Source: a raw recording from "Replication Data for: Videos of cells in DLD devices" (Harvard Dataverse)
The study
The authors recorded human MDA-MB-231 breast cancer cells in suspension flowing through a deterministic lateral displacement (DLD) microfluidic device, a post array that sorts flowing particles by size. The device drawing is marked "DC 16UM", inferred to mean a 16 µm critical diameter. The three published videos cover the array entrance, the array exit and the outlet reservoirs.

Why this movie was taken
It documents one of three collection reservoirs (large, intermediate, small); these are different places, not replicates, and are not known to be simultaneous. Greyscale, transmitted light (inferred); no cell labelling is recorded. Cells are dots a few pixels wide; large dark shapes are the reservoir wall or probably debris or bubbles. The channel is inferred to enter from the left. Illumination is uneven. Scale about 6.5 µm per pixel, inferred from a neighbouring panel. The 200 frames cover 0 to 10 s of playback at about 20 distinct frames per second; real frame interval, duration and flow rate are unknown. No treatment or stimulus is recorded. The movie is cropped from a compressed, annotated MP4 with repeated frames removed; the outlet name and field number 1 are overlays.

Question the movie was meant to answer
What do cells reaching the large-cell outlet reservoir do there, and how are they distributed and moving over the recording?

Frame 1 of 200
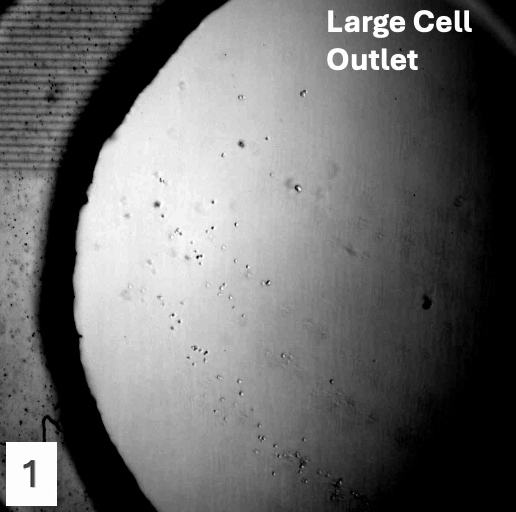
MDA-MB-231 cells, an adherent triple-negative breast cancer line, have been detached and carried in suspension through an array of posts into this collection well. Without a substrate to spread on, such cells usually round up as cortical actomyosin tension draws in their surface, and that rounded, deformable body is what the array sorts. In DLD generally, particles above the critical diameter (inferred here as 16 µm) are bumped sideways at each post, while smaller ones zigzag with the flow. This outlet should therefore be enriched in the largest cells, probably including some late in the cell cycle, and in doublets or clumps, though the label alone does not prove the purity. The movie asks whether arriving cells keep drifting, settle or gather.

At this moment the well already holds dozens of compact bodies, most likely cells, unevenly spread: those that can be seen lie mainly in the half near the inferred inlet side, as singles and small groups, with a denser trail leading away along the lower part of the well. The far side is too dark to show cells, so it need not be empty. Some bodies are crisp and others blurred, so they probably occupy several depths. The groups could be adhering cells or merely neighbours. The larger dark bodies may be clumps or debris. One frame cannot show motion or viability.

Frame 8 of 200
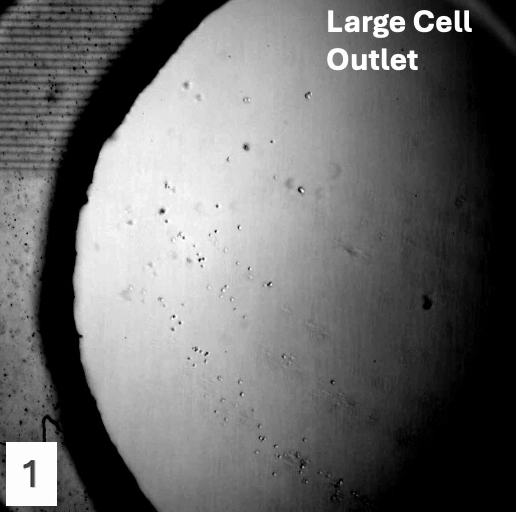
Flow is carrying the suspended cells into the well and letting them slow as the stream spreads. One blurred, cell-like body emerges at the wall near the inferred inlet and another is already just ahead of it; both travel farthest per frame at first and then slow, as expected where a narrow channel opens into a wide reservoir and drag carries cells at the local fluid speed. Cells farther in, in the upper well, shift together by about their own width or a little more, away from the inlet and deeper into the well. Mid-well cells move about half as far or less, and the lower trail is almost still.

This shared, graded motion points to passive transport rather than crawling, which would need adhesion and give each cell its own direction. Small groups keep their spacing, so cohesion can't be told from shared flow. The trail cells have probably settled or lie in slack fluid. One blurred patch in the upper well stays fixed while the crisp cell beside it moves, so it is probably debris or a surface mark. The large dark body on the far side moves too little here to say whether it is fixed, and blur alone does not show sinking.

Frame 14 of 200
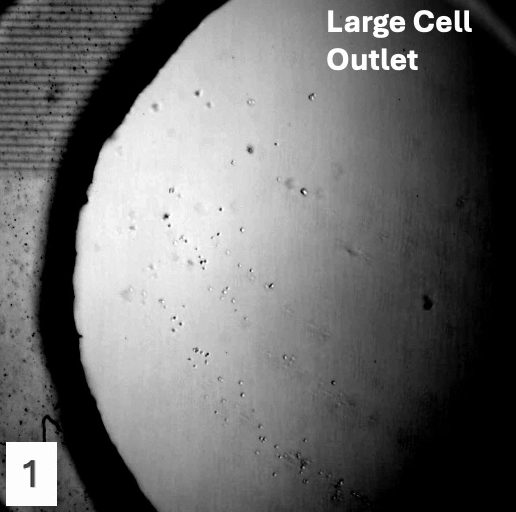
Flow keeps delivering cells: a blurred, cell-like body appears at the upper wall about two frames before the end of this interval, and its step per frame shrinks as it moves inward. The pair that arrived earlier now travels more slowly than this newcomer, though still faster than cells deeper in the well. A very faint second body near the wall may be another arrival. This repeats the slowing expected where the inlet stream spreads, so position in the flow, rather than cell motility, probably sets speed.

The leading cell of the upper group pulls slightly away from a fixed blurred patch beside it, supporting the view that the patch is not a suspended cell. One of the earlier arrivals becomes darker and more compact as it slows, so it has probably changed depth, perhaps sinking toward focus, though rotation could contribute. Mid-well groups creep along without visibly merging, while the lower trail stays almost still.

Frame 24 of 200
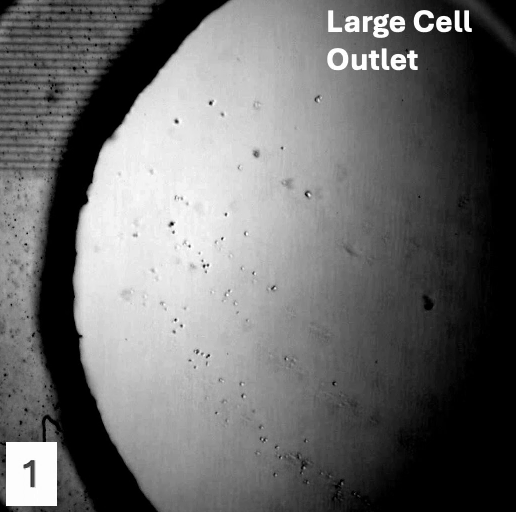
Incoming fluid is fanning out across the well and losing speed, and the suspended cells trace that flow. The cell that recently entered from the upper wall covers about half as much distance per frame by the end of the interval as at its start. The earlier pair moves more slowly while keeping its spacing, and cells deeper in the well creep at a fairly steady pace, which favours position over a general loss of flow. Directions differ too: upper cells drift mainly across the well, while mid-well groups nearer the wall turn more toward the lower trail, as a diverging stream would carry them.

The newcomer sharpens from a blur into a compact body, as an earlier arrival did. This strengthens the case for cells changing depth, though vertical flow where the channel opens could lift them as easily as gravity could sink them. The faint body seen earlier near the wall has travelled well inward, so it was a real arrival, and another faint one follows behind it. The lower trail remains almost still.

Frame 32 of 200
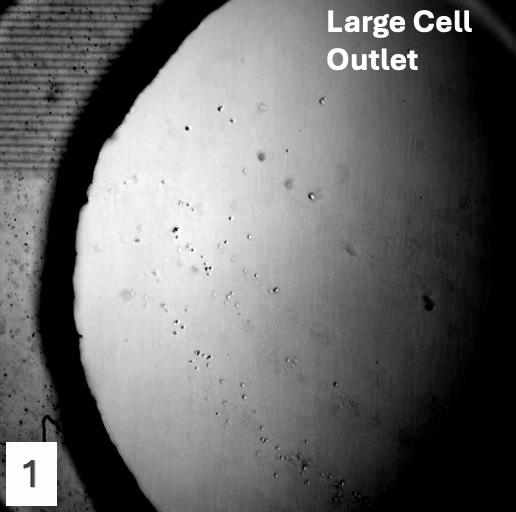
A fresh batch of cells is entering the well and spreading into the slowing stream. Two further faint, cell-like bodies appear near the wall, and with the earlier faint ones they form a loose line of four by the end. The leader, a pale blur at first, becomes a small, crisp dark body as it moves inward, and the next one also sharpens.

Repeated sharpening near the inlet supports a change of depth there, and because arrivals at different points along the wall all do it, it probably belongs to the inflow rather than to any one cell. Whether they rise or sink stays open. In the upper well, a dark blurred body stays blurred while keeping pace with a crisp neighbour, so it is probably suspended at another depth.

The upper trio still drifts about twice as far as cells ahead of it, while mid-well groups creep toward the lower trail with their arrangement intact, and the trail barely moves. Cells are therefore still sorted by local flow, with no visible clumping.

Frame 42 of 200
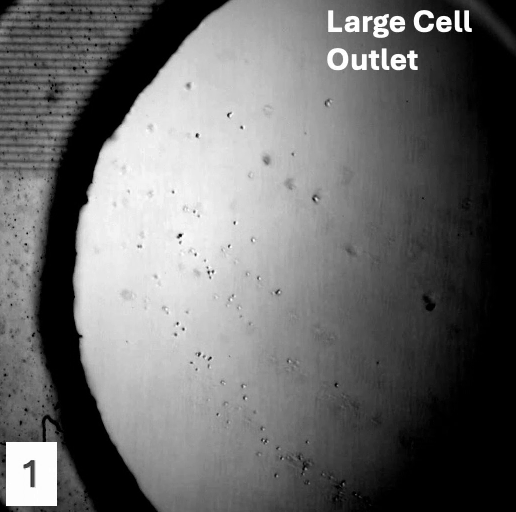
Flow keeps feeding cells into the well, and they now appear to be sorted by depth as well as by position. Near the wall, within the loose line of recent arrivals, a blurred body overtakes a crisp one right next to it, covering roughly twice its distance and heading farther inward. In slow laminar flow, fluid near a surface lags, so the crisp cell probably lies nearer the well floor and the blurred one in faster fluid above; a locally diverging stream could add to the difference. Position across the well, favoured in earlier notes, is therefore only part of what sets speed.

About midway through, a large, blurred body enters at the upper wall, then darkens and tightens as it moves inward, again suggesting a depth change. At least two fainter, cell-like bodies follow lower along the wall. The upper trio still outpaces cells ahead of it, mid-well groups creep onward without visibly merging, and the lower trail hardly moves, so it is gaining few cells yet.

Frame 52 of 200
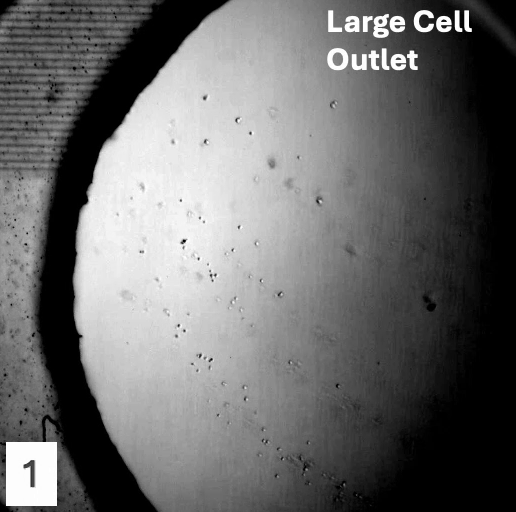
The well is still receiving cells, and the inlet stream keeps dissipating as it spreads. A faint, cell-like body appears off the upper wall about midway through. Just below it, the leading blurred arrival sharpens while its step per frame falls to roughly half. Another blurred arrival farther down the wall darkens and covers more than three times the distance of a small crisp cell just ahead, closing on it. So large a difference over so short a distance supports layered flow, with the crisp cell probably in slower fluid nearer a surface. The pale-to-dark change again suggests movement through focus, but does not show whether cells rise or sink.

Deeper in the upper well, a pale body separates from the fixed blurred patch it had overlapped. The patch is therefore probably a surface mark or debris, and the cell passed without sticking to it. Mid-well groups drift toward the lower trail nearly in formation, and cells farther along that path are slower, so neighbours are carried closer along the stream without needing adhesion. The trail shifts only slightly and gains no obvious newcomers.

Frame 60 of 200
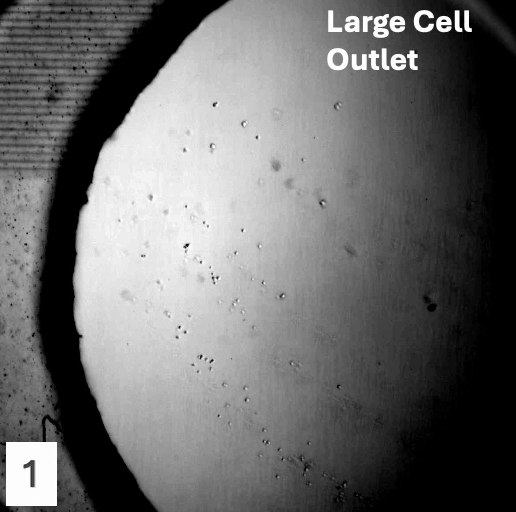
Flow keeps carrying cells inward, and layered speeds remain clearest near the inlet wall. A pale, blurred body draws level with and passes a crisp cell just below it in the upper well, moving about a third farther. Lower along the wall, another arrival changes from a blur to a compact dark body while travelling roughly three times as far as a small crisp cell beside it. Both fit cells riding at different heights, the slower ones probably nearer the floor. A new faint body follows near the wall.

Deeper in, this contrast fades: a large blurred body and a crisp one keep nearly equal pace. Blur alone therefore does not identify the faster layer, and vertical shear may weaken as the stream spreads.

The tight mid-well foursome moves as a set with its spacing kept, by less than the newcomers. Neighbours in the same slow fluid would do this, so adhesion remains untested. The lower trail barely shifts and gains no obvious cells.

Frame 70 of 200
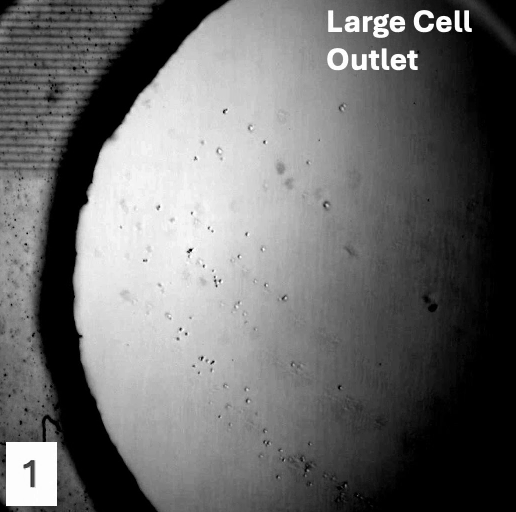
The slowing stream is drawing cells closer together along its path without making them stick. In the upper well, the rearmost crisp cell travels about half as far again as the cell ahead, so their gap narrows. The pale, blurred arrival that passed a crisp neighbour keeps pulling away and closes on the upper trio, still consistent with faster fluid at its height. A small body tucked against one trio cell slips slightly away, so that pair was probably overlapping or only loosely associated.

Slowing alone need not concentrate cells, because an incompressible stream spreads sideways as it slows; enrichment would also need sinking or retention at the floor.

Near the wall, the latest faint arrival moves inward faster than any cell ahead, and another faint, cell-like body appears at the upper wall by the end. The mid-well foursome keeps its arrangement while creeping only slightly, and the lower trail barely shifts, so settling there remains plausible but unproven.

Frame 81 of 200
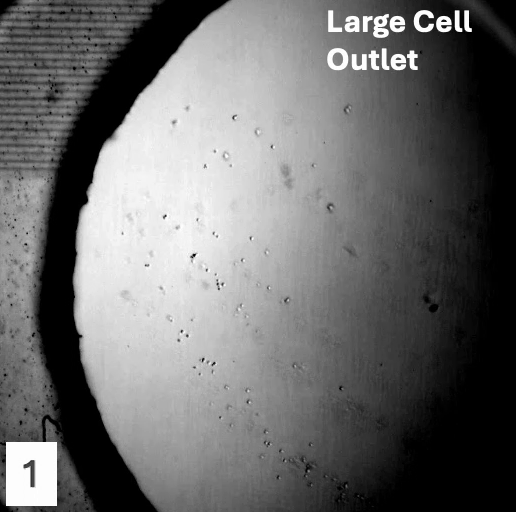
The well receives two more cells side by side, and the layered stream keeps changing who neighbours whom. The faint body at the upper wall and a companion move inward as blurs, then tighten into compact bodies. Their spacing stays nearly constant while the steps of both fall to about half, as expected for two cells carried in parallel into a widening stream; this doesn't show they are attached.

Deeper in, the pale arrival that was closing on the upper trio sharpens too, yet still travels nearly twice as far as the larger trio cell ahead, closing more than a third of their gap. Crispness is therefore not a reliable sign of slow fluid near the floor, as I suggested earlier. The small body once tucked against that larger cell now clearly outruns it, so the two were not firmly adherent. The larger cell has perhaps sunk lower, since settling speed rises steeply with size, but focus also alters apparent size.

Mid-well groups creep on in formation, and the lower trail barely shifts and gains no obvious cells.

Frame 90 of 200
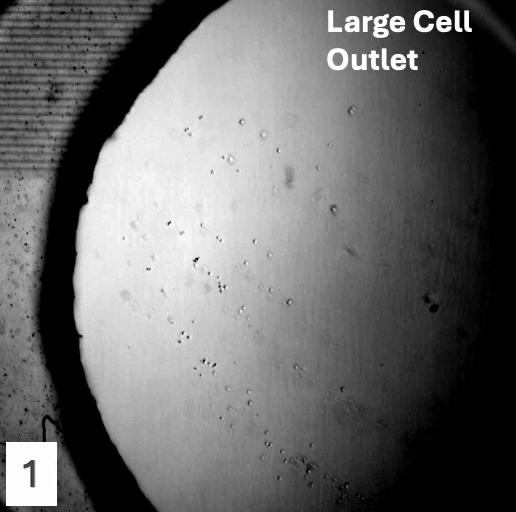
Flow carries the latest arrivals deeper, and one of them proves to be a compact group rather than a single cell. About midway through, the lower blur of the upper pair resolves into at least two, probably three, small bodies that keep travelling together. I counted that pair as two cells before; it now looks like at least three. They may be lightly adherent cells or fragments, or simply neighbours in one fluid layer. If attached, they could have been displaced by the array as one larger particle, but post-array association is equally possible.

The group and its companion move farther than any other crisp cells, roughly twice the step of cells toward mid-well. The formerly pale arrival closes further on the larger trio cell without contact being clear. Deeper in, the large, dark, blurred body that has been drifting across the upper well since the start slides onto the fixed blurred patch, and their outlines merge. The patch itself does not move, so this is a suspended body passing a surface mark or debris, not the patch coming loose. The mid-well foursome creeps on in formation, and the lower trail barely moves.

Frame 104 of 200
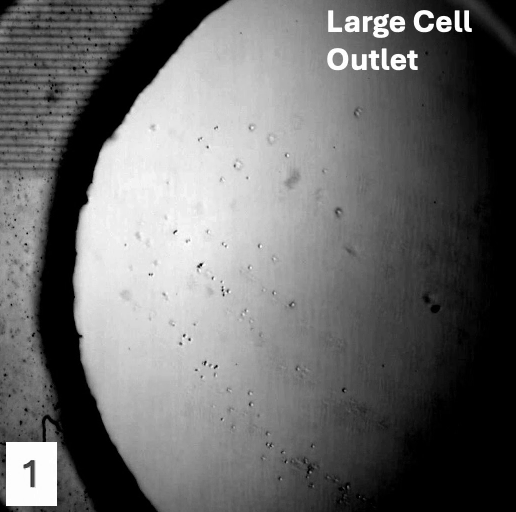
The compact arrival is coming apart in the stream, so its small bodies were not all firmly bound. Its lower member pulls steadily ahead, travelling about a third farther than the two left behind, and the gap roughly doubles. Slightly different heights or diverging streamlines would do this. At least that member was probably a neighbour in the flow, which weakens my suggestion that the whole group was displaced in the array as one large particle; the two left behind still travel as a touching pair.

The formerly pale arrival finally reaches the larger trio cell and overlaps its outline by the end, having moved distinctly farther than it. This could be contact or a pass above or below; whether it continues past will help to tell. The large, dark, blurred body keeps sliding across the fixed patch, as a suspended body crossing a stationary mark would.

A blurred new body enters at the upper wall late in the interval, so delivery continues. The tight mid-well cluster creeps in formation, and the lower trail scarcely moves.

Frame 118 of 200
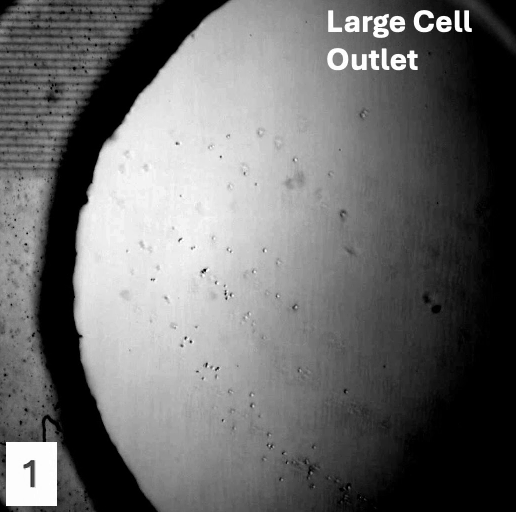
Flow delivers another batch of cells while those already inside spread apart according to their local stream. The blurred newcomer sharpens into a small, dark body and travels about twice as far as the crisp cells ahead of it, yet its step per frame falls by roughly a third to a half, as expected in a widening stream. Behind it, three more blurred, cell-like bodies appear off the upper wall within a few frames of each other; cells entering independently would also bunch like this at times, so no uneven release from the device is needed.

The formerly pale arrival now tests the contact seen earlier: it slides across the larger cell's outline and reaches its lower edge. Firm adhesion looks unlikely, and passage at another depth more likely, though rolling contact remains possible. The leading member of the separating group still outruns its neighbours by about a quarter, widening their gap. The large, dark, blurred body now stands visibly clear of the fixed patch it crossed, so nothing held it there. Mid-well groups keep creeping in formation, and the lower trail is nearly still.

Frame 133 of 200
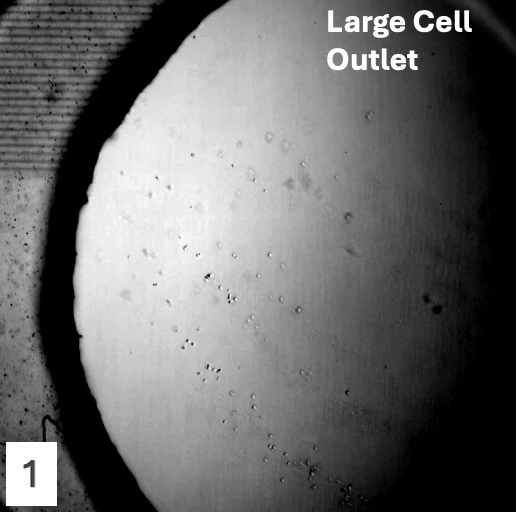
The three newest arrivals show the stream slowing and spreading around them. The two rear bodies each travel about a quarter farther than the one ahead, so the trio shortens along its path, while the gap between those two widens slightly. Incompressible flow entering a wider space does this: fluid is squeezed lengthwise and stretched sideways, with no need for attraction between cells. All three darken from blurs into compact bodies as they slow, repeating the entry-zone focus change without showing whether they sink or rise.

The small formerly pale arrival now lies just beyond the larger cell's lower edge, having moved about a third farther. This favours passage at another depth or brief contact over firm adhesion. The large, dark, blurred body moves farther from the fixed patch and grows more diffuse, so it is still suspended and probably still changing depth.

Two faint, probable cells appear by the upper wall and a small crisp one lies lower along it, so delivery continues. Mid-well groups creep on in formation, and the trail hardly moves.

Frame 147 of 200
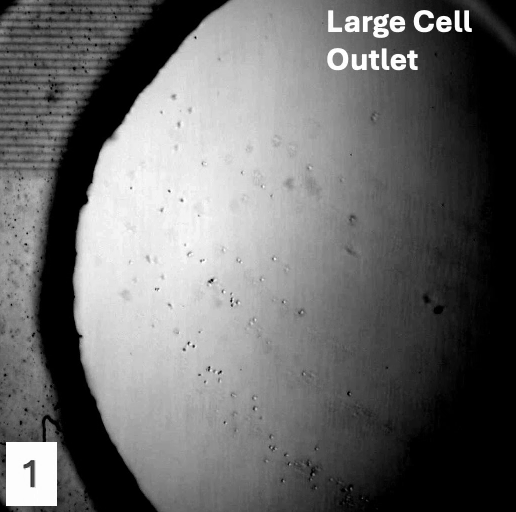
The inlet stream brings in another cluster of cells, split between layers moving at different speeds. The two faint bodies near the upper wall are joined by two more blurred arrivals, and all four darken and tighten as their steps shorten by about half or more, so the faint pair were real arrivals. A small crisp body starts beside one of them but covers less than half its distance. Shear between fluid heights probably explains this, with the laggard nearer a surface.

The previous trio now travels almost in formation, all three covering nearly equal distances. The lengthwise squeezing seen earlier has faded, as expected once they leave the steep slowing zone near the inlet. They still gain on a small crisp cell ahead.

The small, formerly pale body draws clearly away from the larger cell it crossed, going about 40% farther, so any contact was brief and did not hold. Mid-well groups creep intact, and the lower trail barely shifts.

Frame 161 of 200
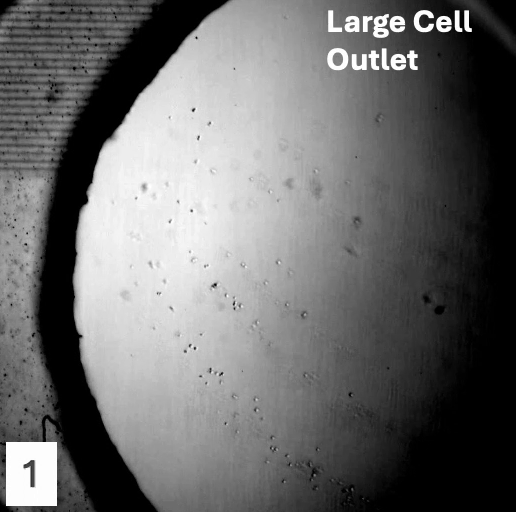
Flow carries a large, dark, blurred body in from the upper wall, and it loses most of its speed close to the inlet: its step per frame falls by about two thirds as it tightens toward focus. It also passes a small crisp body that covers much less distance, again fitting layered speeds. It may be an unusually large cell or a clump, but defocus inflates its outline, so size stays unresolved. Two faint bodies ahead of it also sharpen as they travel inward.

The four previous arrivals now keep almost identical steps and spacing, about twice as far as a small crisp neighbour. Like the earlier trio, which still holds its shape at a slower pace, they have probably left the strongest deceleration zone and share one stream layer. Cells this far apart moving as a set need no adhesion.

Mid-well groups creep intact toward the lower trail, which barely shifts, so arrivals near the inlet are not yet visibly enlarging it.

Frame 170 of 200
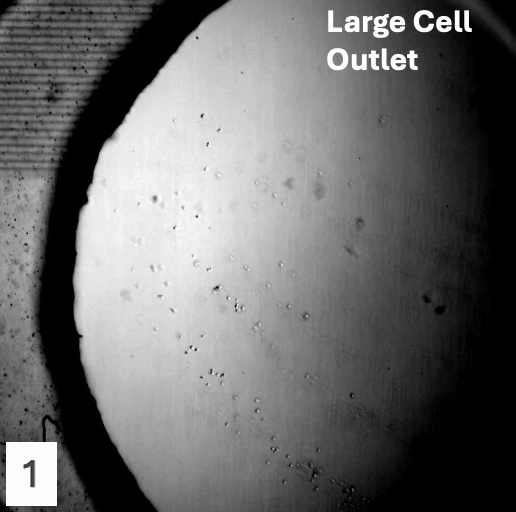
The large, dark arrival is settling into the stream's slower, steadier drift. Its step per frame now falls by only about a sixth, so most of its braking happened close to the inlet. It also tightens into a smaller body, still darker and larger than its neighbours. Defocus had therefore inflated its outline, but a large cell and a tight clump both remain possible. It still travels about a quarter farther than the small body just ahead, narrowing their gap, so bulk is not holding it back. Whatever its size, it probably has not yet reached the slow fluid near a surface.

The earlier set of four keeps its arrangement, and its rear member closes on a crisp cell that moves only about half as far, again fitting layered flow. A faint, probable new cell appears off the upper wall late on. Mid-well groups creep intact, and the lower trail barely shifts, so nothing yet shows arrivals joining it.

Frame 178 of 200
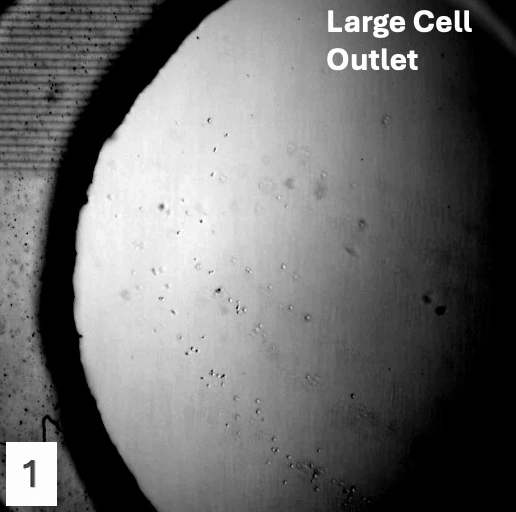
The inflow is fanning out from the inlet-side upper wall, and the drifting cells show its directions. The faint arrival I called probable is real: it darkens slightly and heads mostly down along the wall, about half as far again as the large dark body. That body moves diagonally inward, while small bodies in the top of the well travel almost straight across. This position-dependent spread of headings fits passive transport in a diverging stream, not cells steering themselves.

The large dark body now moves only slightly farther than its small neighbours, so the one-third speed difference noted earlier has mostly gone. It has probably joined their stream layer, but a single cell and a clump remain indistinguishable.

The set of four keeps roughly its shape, although one member edges ahead, and its rear member still gains on the slower pale, crisp cell beside it. A very faint patch near the wall may be another arrival. Mid-well groups creep intact, and the lower trail barely moves and gains no obvious cells.

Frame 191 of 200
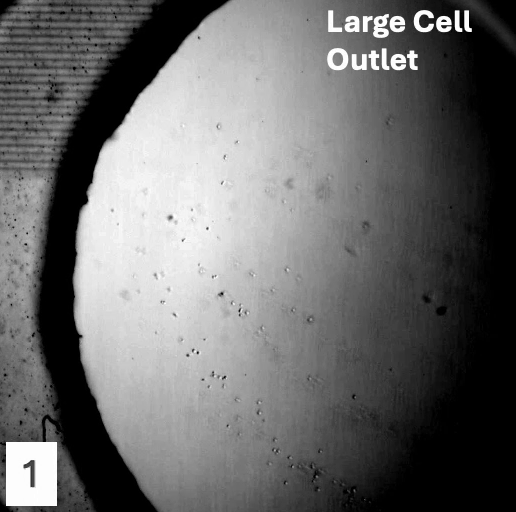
Flow in the well still falls off steeply with distance from the inlet, which keeps the suspended cells in graded motion. Recent arrivals move roughly ten times as far as cells in the lower trail, with mid-well groups in between. The very faint patch near the upper wall was most likely a real arrival: it has become a clearer, blurred body well inside, and its step per frame falls by about half.

The large dark body now advances almost exactly with the small bodies just behind and ahead of it, supporting the view that it has joined their stream layer. Its size alone is therefore not setting its speed here. The rear member of the four has almost reached the slower, pale crisp cell, going over half again as far. Contact or a pass at another height both remain possible; the earlier crossing did not hold. The wall-side arrival tightens as it keeps travelling down along the wall. The trail gains no obvious cells.

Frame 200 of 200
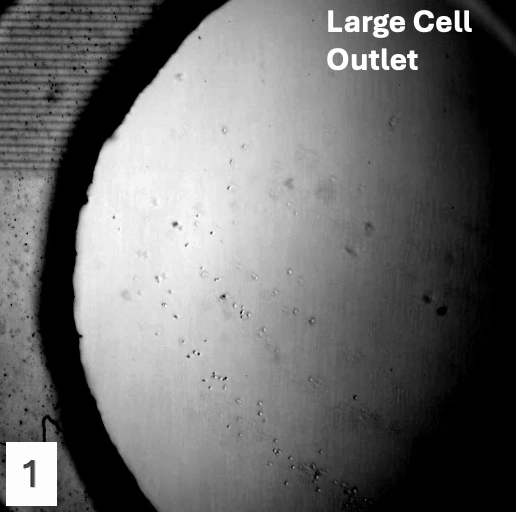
The inflow is still delivering cells as the recording ends: a blurred, cell-like body enters near the upper wall in the last frames, already moving faster than any body ahead. The previous blurred arrival heads diagonally inward, covering nearly twice the distance of the large dark body, which still keeps pace with its small neighbours.

The rear member of the four has now met the slower pale cell and overlaps its outline. The movie stops before showing whether they separate, so contact and a pass at another height remain equally open.

The mid-well foursome creeps on as a set, while the lower trail shifts barely at all and gains no obvious cells. Over this recording, then, cells enter singly and in small groups at no more than chance irregularity, decelerate and fan out passively, with no convincing crawling or lasting new aggregation. Mid-well groups have also slowly changed shape, shortening along the flow, as passive neighbours in a slowing, spreading stream would. The trail probably holds cells that settled earlier or ride slack fluid, but this movie never shows an arrival joining it, nor tests viability or sorting purity.

